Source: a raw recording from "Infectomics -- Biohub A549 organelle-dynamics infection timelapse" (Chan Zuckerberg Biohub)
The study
Live A549 human lung adenocarcinoma cells carrying a fluorescent organelle reporter and a viral-infection sensor are filmed in 3D on Mantis, a label-free and light-sheet microscope, uninfected or infected with Zika or dengue virus. With this marker there are 12 uninfected, 6 Zika and 12 dengue fields.

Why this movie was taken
It is one field of that survey, not chosen for what it shows: dengue virus, MOI 5, well C4. Other fields of this well may overlap it. Top: fluorescence, green = G3BP1 (cytosolic; gathers in stress granules), magenta = mCherry viral sensor. From general knowledge, not the record, such sensors are anchored in the endoplasmic reticulum and move into the nucleus once cut by the viral protease. Bottom: label-free phase, one plane, same field. 44 frames, 27.6 min apart, 4 to 23.8 h after infection (taking the archive's time as the first frame); 0.183 µm per pixel. Frame 40 is empty and black. Fluorescence is a projection that may miss part of the cells' depth; contrast is fixed, gamma 0.7, and bright parts can saturate. Bleaching, drift and focus are uncorrected.

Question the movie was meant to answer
Do the distributions of G3BP1 and the sensor, and the cells' appearance in phase, change over this period, and if so when and in which cells?

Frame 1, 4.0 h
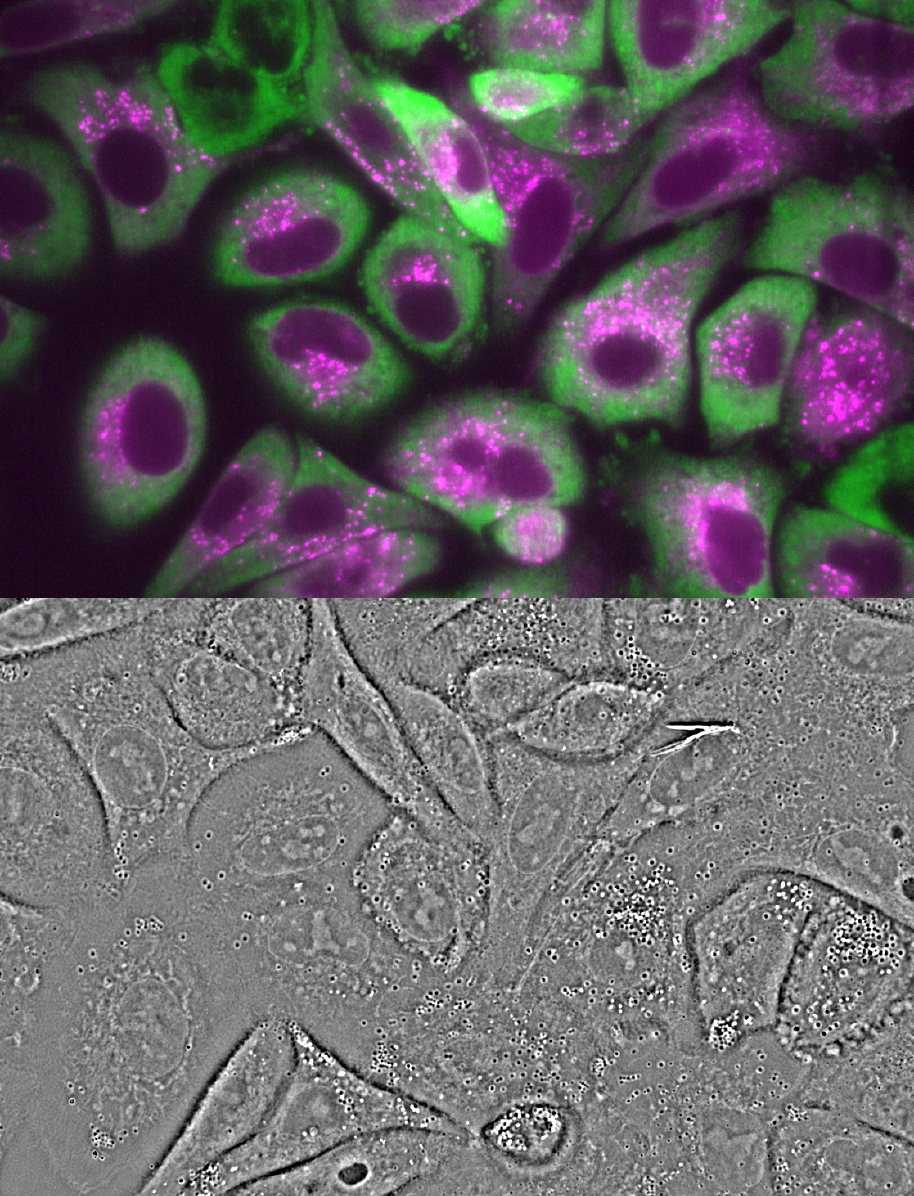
These A549 cells carry two reporters that dengue could shift. G3BP1 is an RNA-binding protein, normally dispersed in the cytosol. When translation initiation stalls, it condenses with untranslated mRNA into stress granules, which flaviviruses are known to suppress in many settings. The mCherry sensor is probably tethered to the ER, where dengue translates its polyprotein and assembles NS2B-NS3 protease; cleavage should free mCherry to enter the nucleus. The movie therefore asks which cells accumulate active protease, when, and whether they mount a stress response.

At 4 h the cells look largely unstressed. G3BP1 is smooth through the cytoplasm and excluded from nuclei, with no clear stress granules; its level varies between cells, probably reflecting reporter expression. The sensor forms a perinuclear haze and many bright puncta, perhaps mCherry persisting in lysosomes or aggregated protein. Most nuclei hold only a faint, even signal, a baseline that could be leak or out-of-focus light. It is somewhat stronger in a few cells, too little to call cleavage, and two neighbouring G3BP1-positive cells show almost no sensor, so they could not report infection. Phase shows mostly spread cells with intact nuclei, nucleoli and refractile droplets or vesicles; one small, rounded granular cell may already be dying.

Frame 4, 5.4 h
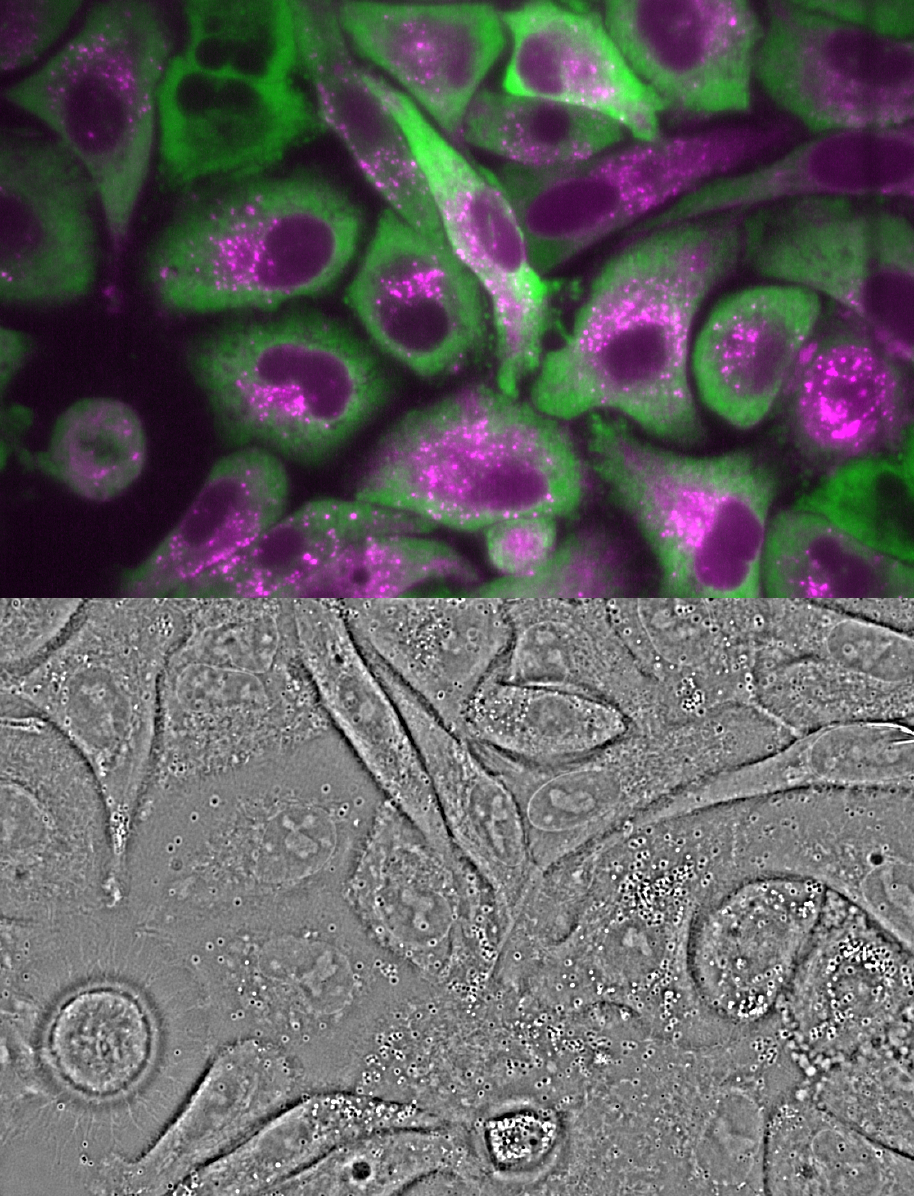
One well-spread cell is probably entering mitosis. Between 4.9 and 5.4 h it contracts into a smooth sphere held by fine radial retraction fibres, with no blebbing. Its large, sharply bounded nucleus is no longer visible; G3BP1 and sensor now surround a small dim centre, plausibly condensed chromosomes. Rounding before death is possible, so division or fragmentation should decide. Once the nuclear envelope opens, nothing keeps the sensor out of the nuclear space, so mixing in this cell would not report protease.

The other cells are mainly migrating and changing shape; the G3BP1-rich spindle cell stretches between its neighbours. Their G3BP1 stays diffuse and their nuclei keep the dim sensor baseline, giving no sign yet of stress granules or cleavage. Sensor puncta shift but stay clustered beside the nucleus, in one cell filling its indentation, which fits lysosomes or Golgi-associated vesicles gathered near the centrosome. The small granular cell stays rounded and still retains both reporters.

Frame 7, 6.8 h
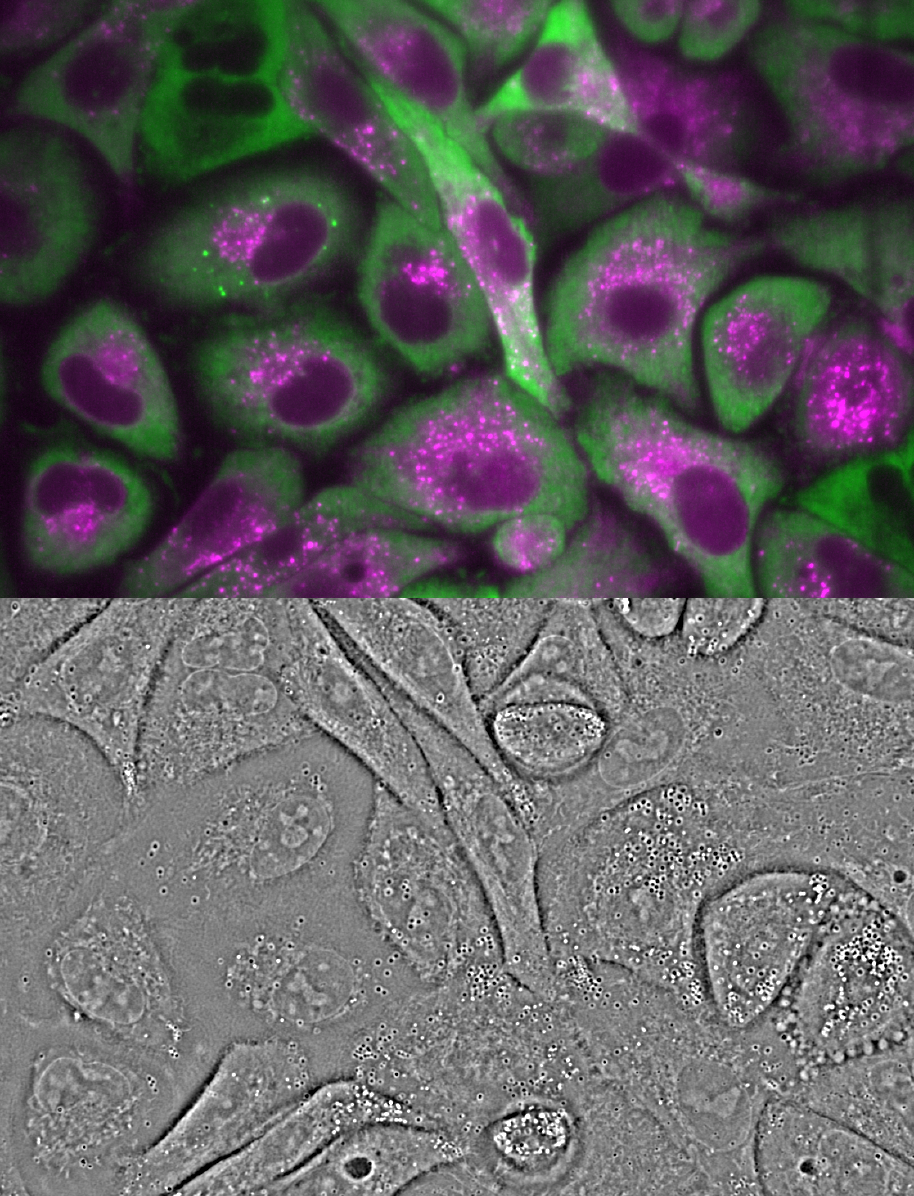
One cell has begun condensing G3BP1 into granules, the first stress-granule-like response here. Its G3BP1 was smooth through 5.8 h; by 6.3 h many small foci dot the cytoplasm around the nucleus, and at 6.8 h fewer, distinct ones remain, suggesting fusion or partial dissolution. Neighbours in the same medium stay diffuse, so the trigger is probably internal. Viral double-stranded RNA activating PKR, which phosphorylates eIF2α and stalls initiation, would fit, but other stresses are possible. The cell's nuclear sensor remains at baseline, so protease activity is not shown.

The rounded cell was indeed in mitosis: by 5.8 h it had become two daughters, which then respread. Both rebuilt nuclei that exclude G3BP1, with sensor gathered beside them, so division left no lasting nuclear sensor accumulation. A second cell at the field's edge rounds by 6.3 h and appears as a pair at 6.8 h, so proliferation continues. The small granular cell remains rounded.

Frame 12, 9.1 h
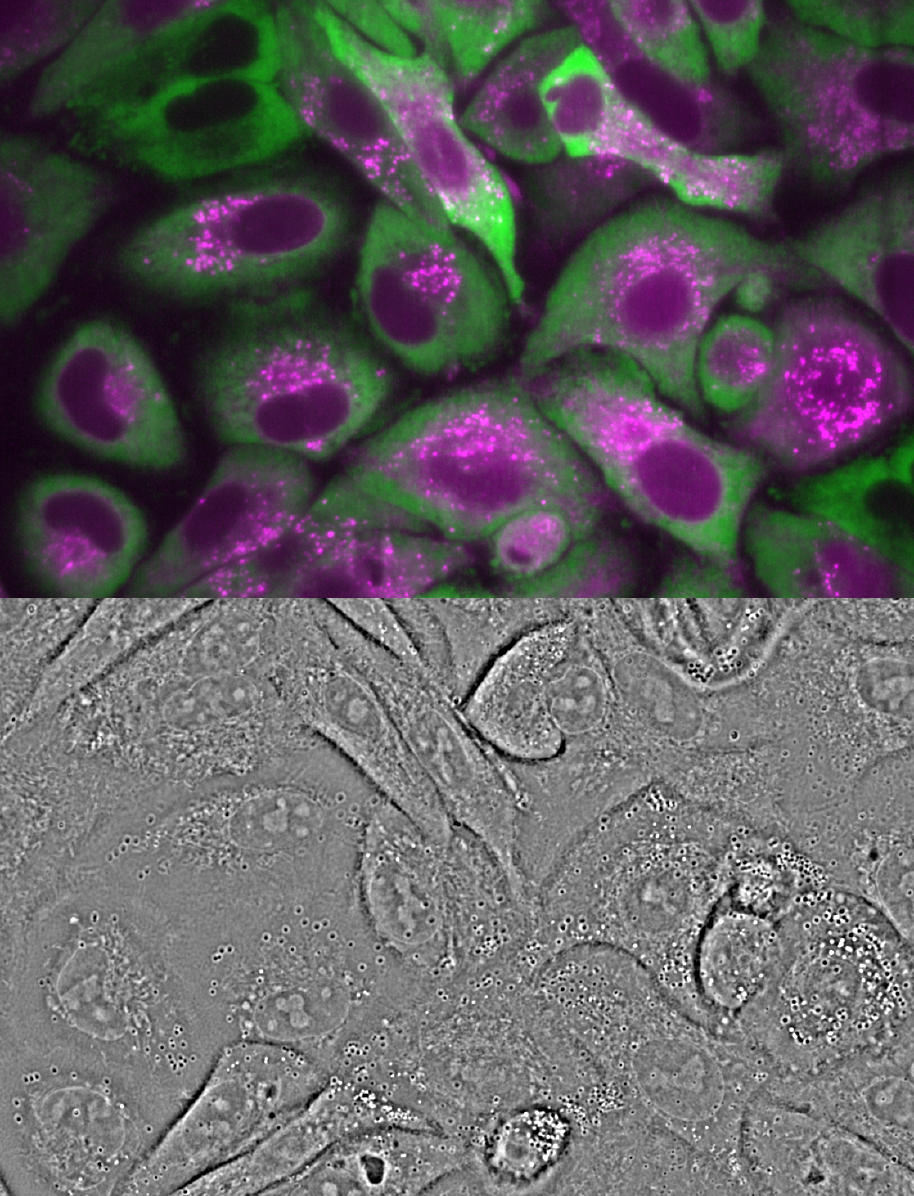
The stress response has reversed: the granule-forming cell has lost its distinct G3BP1 foci. Only faint remnants persist after 7.2 h, and by 9.1 h its G3BP1 is diffuse again while the cell stays spread with an intact nucleus and nucleoli. This fits translation restarting after a short stall, perhaps by eIF2α dephosphorylation. Viral suppression of granules is possible, but the movie cannot separate it from ordinary recovery.

A G3BP1-positive cell beside the strongly sensor-loaded cell rounds abruptly by 8.1 h and becomes two unequal bodies by 8.6 h. The smaller is dim and irregularly granular in phase, and the larger keeps most sensor puncta. Unequal fragmentation or death is possible, but so is division with one daughter partly outside the fluorescence depth; respreading should decide. The sensor-loaded neighbour's puncta become larger and ring its nucleus, plausibly vesicle fusion or clustering rather than cleavage.

Nuclear sensor stays near baseline in most cells. In the large spread cell next to the dividing one it has crept up by about 60% since 7.7 h, a possible first sign of cleavage, but the level is still within the range of uninfected nuclei. The two G3BP1-rich elongated cells keep migrating, one shortening its tail.

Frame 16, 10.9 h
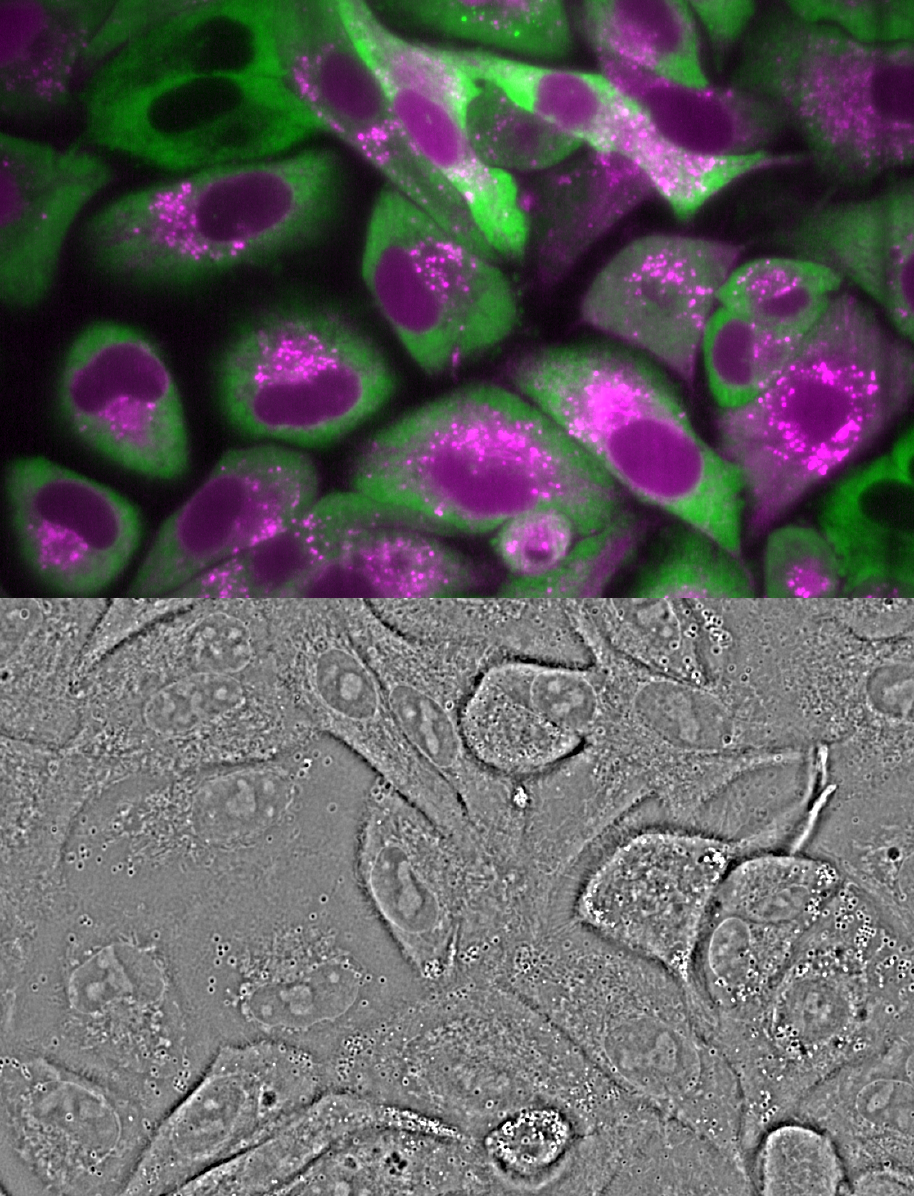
The first convincing nuclear sensor build-up appears before any division. In the large spread cell beside the dividing pair, nuclear sensor climbs steadily to about 2.5 times its earlier level by 10.4 h, while the cell is still flat and its nuclear envelope evidently intact. Protease cleavage freeing mCherry for import would explain this, and its timing fits an ER-anchored dengue reporter elsewhere, which began moving at about 8 h (PMC9640912). The tall central cell and spindle cell rise more weakly, so onset is uneven.

The large cell then contracts sharply by 10.9 h. Its sensor-filled nucleus gives way to a dim centre where G3BP1 and sensor mix, suggesting nuclear envelope breakdown at mitotic entry, though it is still angular and acute retraction before death is possible.

The unequal pair now reads as a completed division: by 9.5 h both bodies carry G3BP1 and sensor, and by 10.9 h they have flattened into two daughters with nuclei that exclude G3BP1. A cell at the field's edge has also rounded by 10.4 h and appears as two bodies at 10.9 h, probably another division.

A cell cut by the opposite edge, near the G3BP1-rich elongated cells, shows several distinct G3BP1 foci at 10.9 h, possibly a second, separate stress-granule response. Elsewhere G3BP1 stays diffuse.

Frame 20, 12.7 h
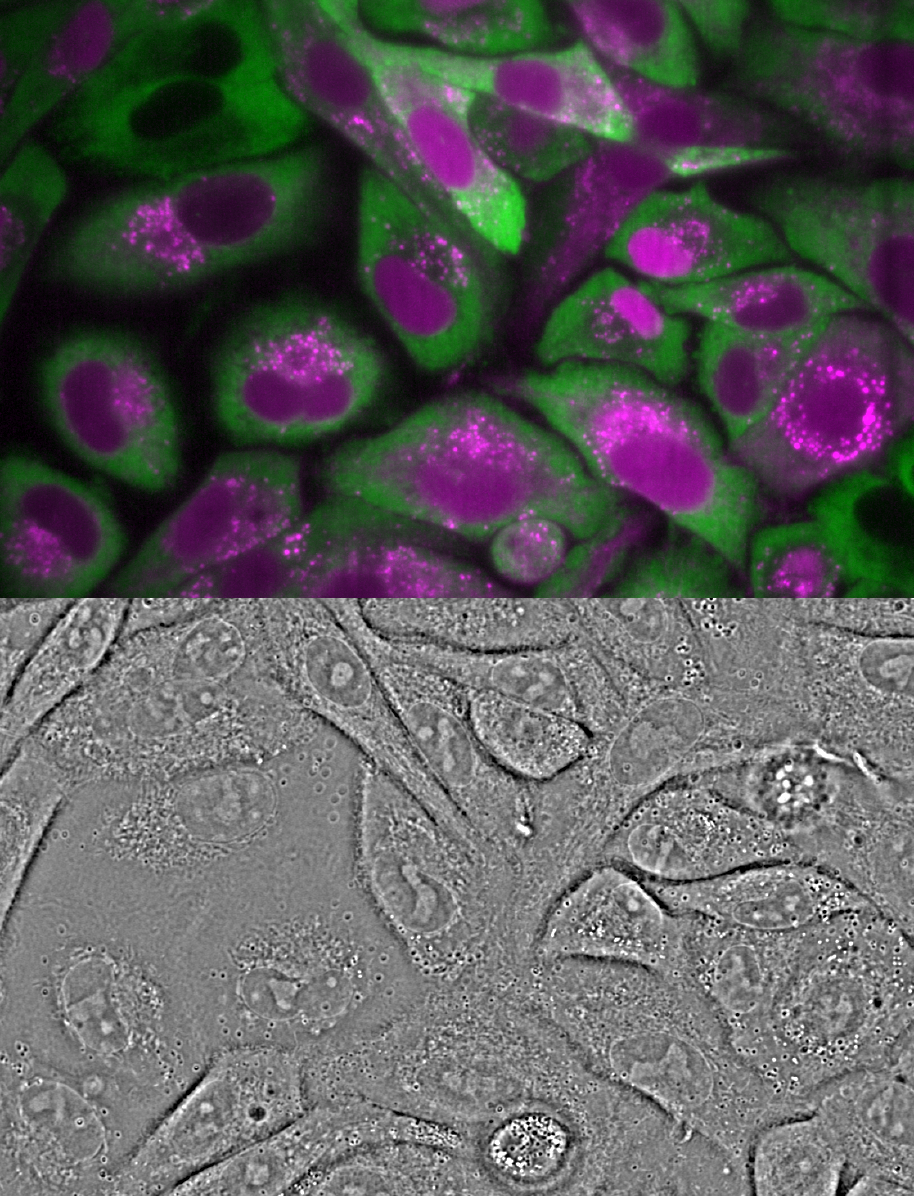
The large neighbour was in mitosis, and its daughters gather the sensor it had already freed. It splits by 11.4 h. By 11.8 h both small, reforming nuclei shine well above any earlier nucleus and stay bright while the daughters respread. As they fill, the cytoplasm loses the diffuse sensor haze seen at 10.9 h and looks more purely G3BP1-positive. This suggests a soluble mCherry pool, dispersed at envelope breakdown, being re-imported. Since the mother's nucleus was brightening before she rounded, viral cleavage probably supplied much of that pool; packing into smaller nuclei makes it more conspicuous. Earlier daughters in this field stayed dim, as do daughters in an uninfected field, so division alone does not routinely produce this.

Nuclei also brighten moderately in three undivided cells: the G3BP1-rich spindle cell, the tall central cell and the sensor-loaded cell below the new daughters, each now roughly double its early level. That is consistent with early protease activity. Most others stay near baseline, so onset is uneven; the cell that made the first granules has, if anything, a dimmer nucleus than before.

G3BP1 remains diffuse in these brightening cells, and the foci in the edge cell no longer stand out.

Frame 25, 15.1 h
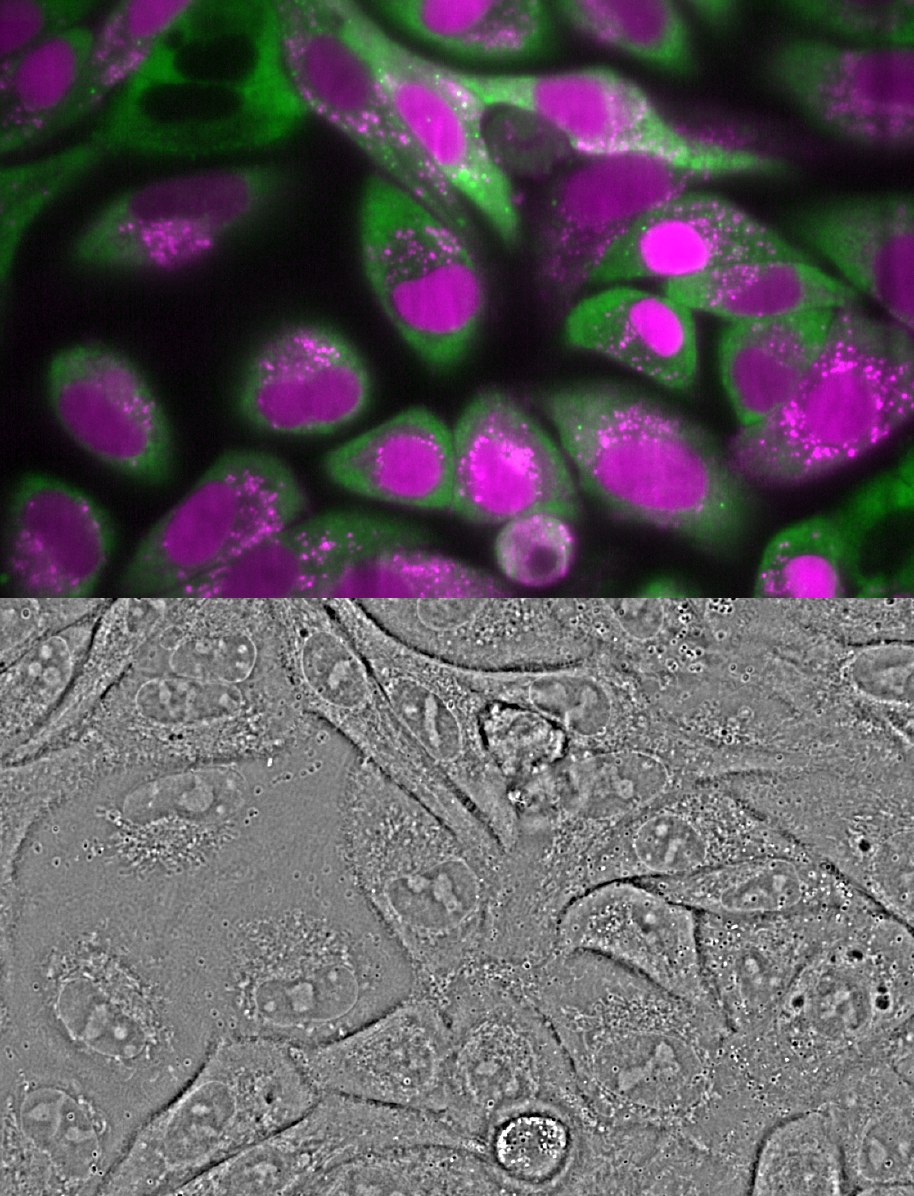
Infected-cell physiology now seems to be diverging: some cells raise a stress response while nuclear sensor builds up. The sensor-loaded cell below the bright daughters, whose nucleus was already brightening, condenses G3BP1 into scattered foci by 13.2 h. They thin out through 14.6 h and are nearly gone at 15.1 h. The upper bright daughter makes many small foci at 14.6 h, mostly lost one frame later. The G3BP1-rich spindle cell forms foci in its tail by 14.1 h and still holds some at 15.1 h. Transient eIF2α phosphorylation after RNA sensing would fit, so protease activity, if present, does not prevent granules forming.

The tall central cell's nucleus brightens more than twofold without division, strengthening the case for cleavage, and the puncta-ringed cell's nucleus follows. Part of the appearance at 15.1 h could reflect an optical-depth shift, since thin cell margins fade, but most of the rise came before it.

The large G3BP1-positive cell rounds at 14.1 h and divides by 14.6 h; its daughters' nuclei refill with sensor. Beside the elongated cells, a small cell contracts at 14.6 h: its G3BP1 dims and no longer spares a nucleus, and by 15.1 h its margin is rough and granular. Mitotic entry or an injured, shrinking cell could both look like this.

